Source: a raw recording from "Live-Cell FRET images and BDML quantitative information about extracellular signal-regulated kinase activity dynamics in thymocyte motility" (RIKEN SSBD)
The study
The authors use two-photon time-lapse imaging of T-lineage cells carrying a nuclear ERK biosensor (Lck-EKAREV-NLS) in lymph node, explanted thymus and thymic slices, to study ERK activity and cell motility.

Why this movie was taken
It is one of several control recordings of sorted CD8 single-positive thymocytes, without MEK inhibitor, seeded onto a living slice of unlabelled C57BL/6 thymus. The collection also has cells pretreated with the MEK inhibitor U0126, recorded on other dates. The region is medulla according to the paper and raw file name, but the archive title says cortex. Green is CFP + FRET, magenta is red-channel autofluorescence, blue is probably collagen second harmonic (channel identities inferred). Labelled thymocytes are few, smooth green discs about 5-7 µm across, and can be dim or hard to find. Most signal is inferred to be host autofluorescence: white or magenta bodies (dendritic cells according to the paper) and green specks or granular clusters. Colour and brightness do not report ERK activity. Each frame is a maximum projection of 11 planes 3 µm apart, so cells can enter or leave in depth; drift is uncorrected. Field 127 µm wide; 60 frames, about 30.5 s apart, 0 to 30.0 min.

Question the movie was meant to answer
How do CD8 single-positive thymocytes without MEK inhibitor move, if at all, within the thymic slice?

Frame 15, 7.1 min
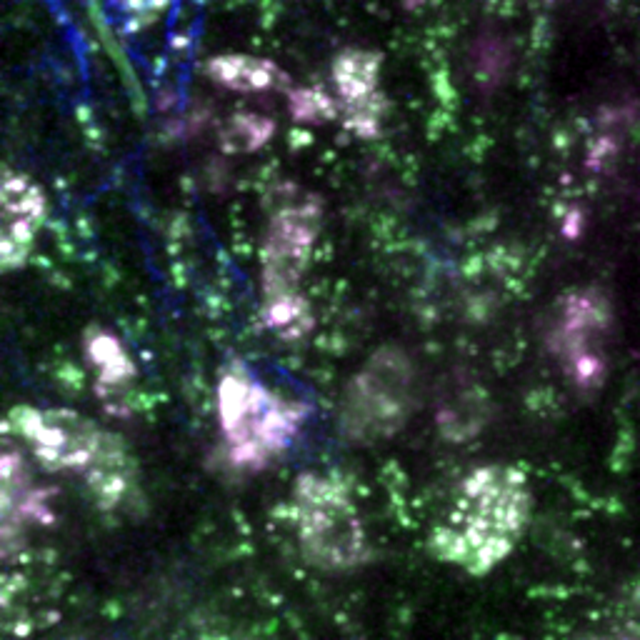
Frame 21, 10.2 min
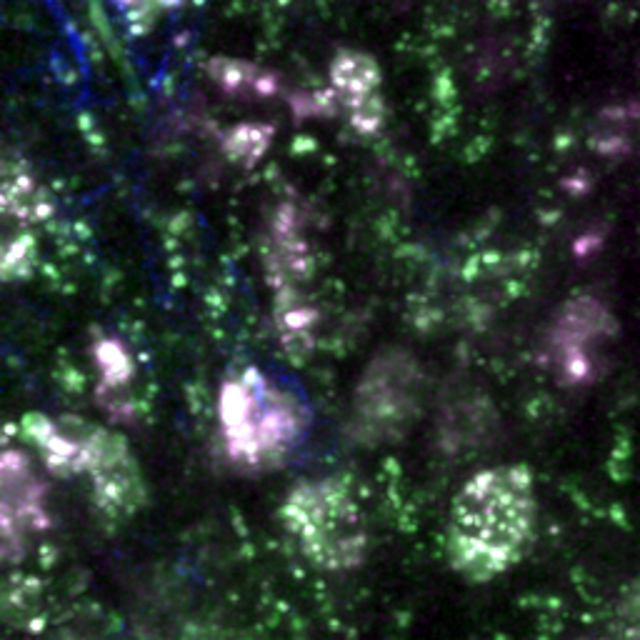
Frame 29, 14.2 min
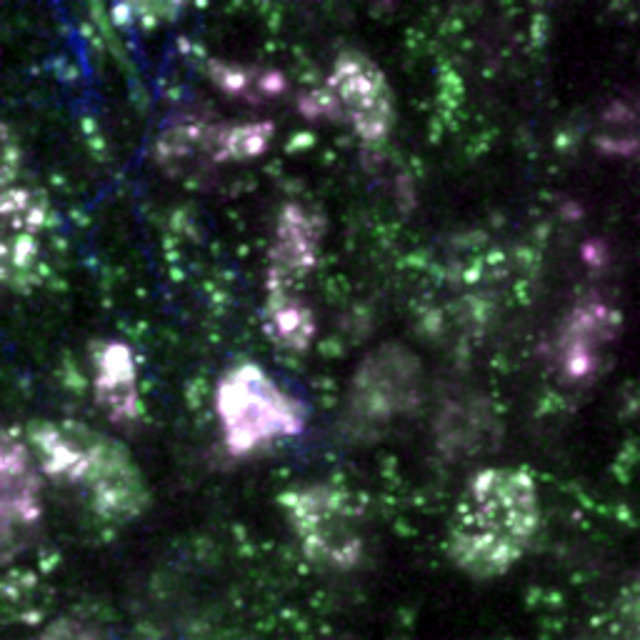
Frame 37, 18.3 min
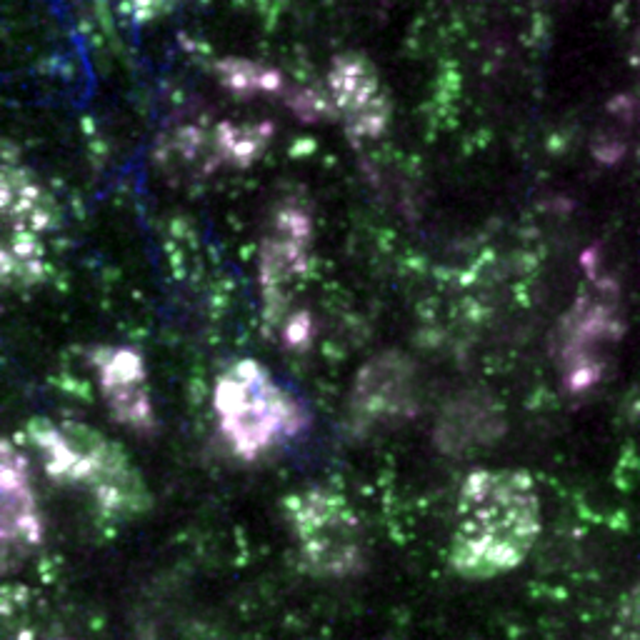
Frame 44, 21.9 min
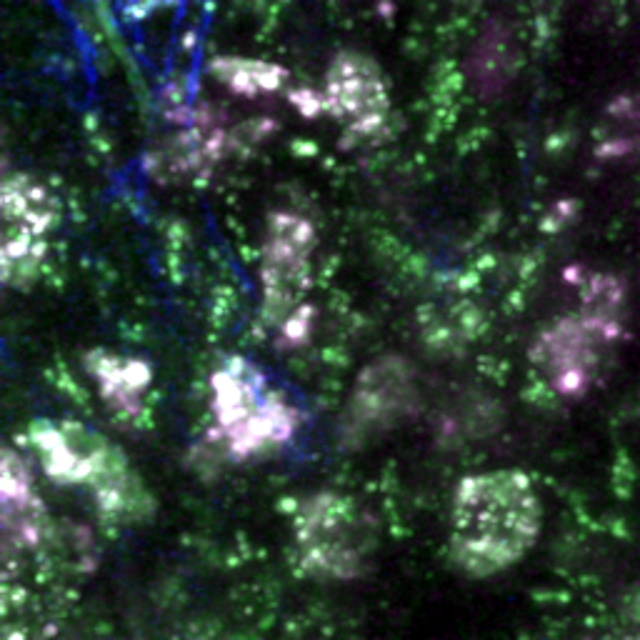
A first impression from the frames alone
Small phagocyte's granule mass reverses long before its protruding edge switches sides. Seen: the brightest granule moves away from the larger phagocyte until about 7 min, then travels back toward it by roughly 11 µm by 30 min (about 0.5 µm/min, including slight drift). Pale granule-free fronts still form on the old side until about 20-21 min. The opposite tip appears only at about 24.4 min, and the cell then becomes a spindle. Organelle displacement therefore leads the new front by more than 10 min. In classic crawling, protrusion leads and organelles follow. Inference: the granules may follow centrosome or microtubule repositioning that sets the next front, or the cell may be pulled by an unseen contact. Rotation of the cell in depth could also contribute.

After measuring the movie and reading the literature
One bright granule shifts before its cell turns
In one autofluorescent cell of a mouse thymus slice, the brightest granule crossed toward one side of the cell while the cell still re-formed its old pointed edge, and a new tip then appeared about 55-85 degrees round from the old one; none of 28 other tracked cells showed the same lead.

First, what limits this: the lead is seen in 1 of 29 tracked cells, and in 1 of the 4 whose granule offset shifted by more than 3 um. The tests that would settle it, 3D tracking and a membrane label, cannot be run on these projections.

The cell is a small autofluorescent body, probably a host dendritic cell or macrophage (inferred; the paper calls such bodies dendritic cells). Its brightest granule drifts left until 7-8 min, then travels right by 10.5 um at about 0.5 um/min. Drift is too small to produce this. From 8 to 23 min the left edge hardly moves and the right edge advances about 4 um, while the granule passes from 45% to 76% of the projected width. A pale process on the old upper-left side re-forms at about 16-17 and 19-20 min. A new upper-right tip is clear at 24.4 min and the cell becomes a spindle.

The first reading needs three corrections. Only the brightest granule leads: 6.0 um by frame 46, against 1.2 um for the remaining bright mass. The polarity change is a turn of 55-85 degrees, and the new tip does not point at the larger phagocyte. The lag of more than 10 min compares the onset of a slow movement with a tip becoming visible; at half-rise the lead is about 3 min over the right edge and 6 min over the new front, and at quarter-rise one mask gives only 1.5 min. In the red masks the lower-right margin moved before the granule's half-rise.

In this cell, granule offset change precedes body movement by 3 min (r=0.66; 0.53 after trend removal, p=0.03 uncorrected for 29 cells). No other cell met the same criterion, though most could not have shown it because their granules hardly shifted.

The best account is ordinary turning of one phagocyte whose large granule reaches the new front side early. Rolling in depth is the main rival: a projection of planes 3 um apart could make a granule fixed to one side appear to cross the cell. Overlap of two cells and an unseen dim front also remain. Centrosome or microtubule control is untested.

The nearest opened work is PMC7265309: in dendritic cells the MTOC sets the path while losing protrusions retract. In medaka leukocytes the MTOC wanders front to back without relation to speed (PMC4197085). What is left as new is one projected example with a granule. The source-paper passages read treat these cells as autofluorescence to be masked. This is a minor lead.

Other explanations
(a) Cell rolling or tilting in depth, so a granule fixed to one side sweeps across the projection: about 27%. For: one granule moves while the others lag, and the lower lobe changes shape. Against: the granule ends beside a real new tip and the whole body follows by about 6 um. The projection could have produced the apparent crossing and cannot exclude this.
(b) Two overlapping cells, a bright granular one over a dim magenta one (lower lobe, frames 18-45): about 13%. For: different hue and texture. Against: by frames 54-60 one continuous spindle body.
(c) The new front was there earlier but too dim, or hidden beside the clipped granule: about 10% as the full account. For: the right edge at granule level and the lower-right edge rose before the tip. Against: pale processes are visible on the old side at the same time.
(d) Lateral drift: excluded for the x shift. Focus change could alter which parts are visible and is not excluded for the shape changes.
(e) Pull by the larger phagocyte: no contact seen and the new tip points elsewhere; unlikely, untested.

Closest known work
Nearest: PMC7265309 (passages opened), dendritic cells in pillar mazes and channels. Side protrusions explore, the MTOC prescribes the path of the cell body, and losing protrusions are retracted once the MTOC passes. Same: an internal organelle commits to a side while another protrusion persists. Different: MTOC not granule; competing protrusions exist before MTOC passage; in vitro, chemokine gradient. Left as new: only a single projected example of a large granule in a thymic slice cell shifting before a visible new tip.
PMC4197085 (passages opened): medaka myeloid cells; the MTOC shifts between front and back of the nucleus with nuclear and MTOC rotation, unrelated to speed. Same: internal landmarks wander in moving leukocytes. Different: no granules, and no lead before a turn in the passages read; it makes a chance shift plausible.
PMC9179490 (not opened, abstract): centrosome mostly behind the nucleus in Dictyostelium.
PMC5863766 (not opened, abstract): distinguishes rear-driven from front-driven starts, so protrusion-first is not universal.
PMC6525199 (not opened, opening only): two-photon imaging of thymocytes with thymic APCs.
No paper found in which a granule or phagosome leads a turn of a thymic phagocyte (searches 7, 8, 21, 22, 29, 33, 36, 37); a limited search.

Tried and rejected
The white speck beside the cell was rejected as a fixed reference because it moved about 6 um by frame 19. First masks leaked into green specks and were replaced by opened, excluded masks at several thresholds; the green mask remained unstable. The first group test gave 0.05 for a track at the focal cell's position, so it could not detect the visible case. The second test detects it; the third added trend removal, a time-shift null and per-cell counts. In a check the correlation at zero lag is negative in three movies (-0.37, -0.13, -0.37), as expected when outline jitter enters both terms, so small positive values at +3 min should not be read as a lead.

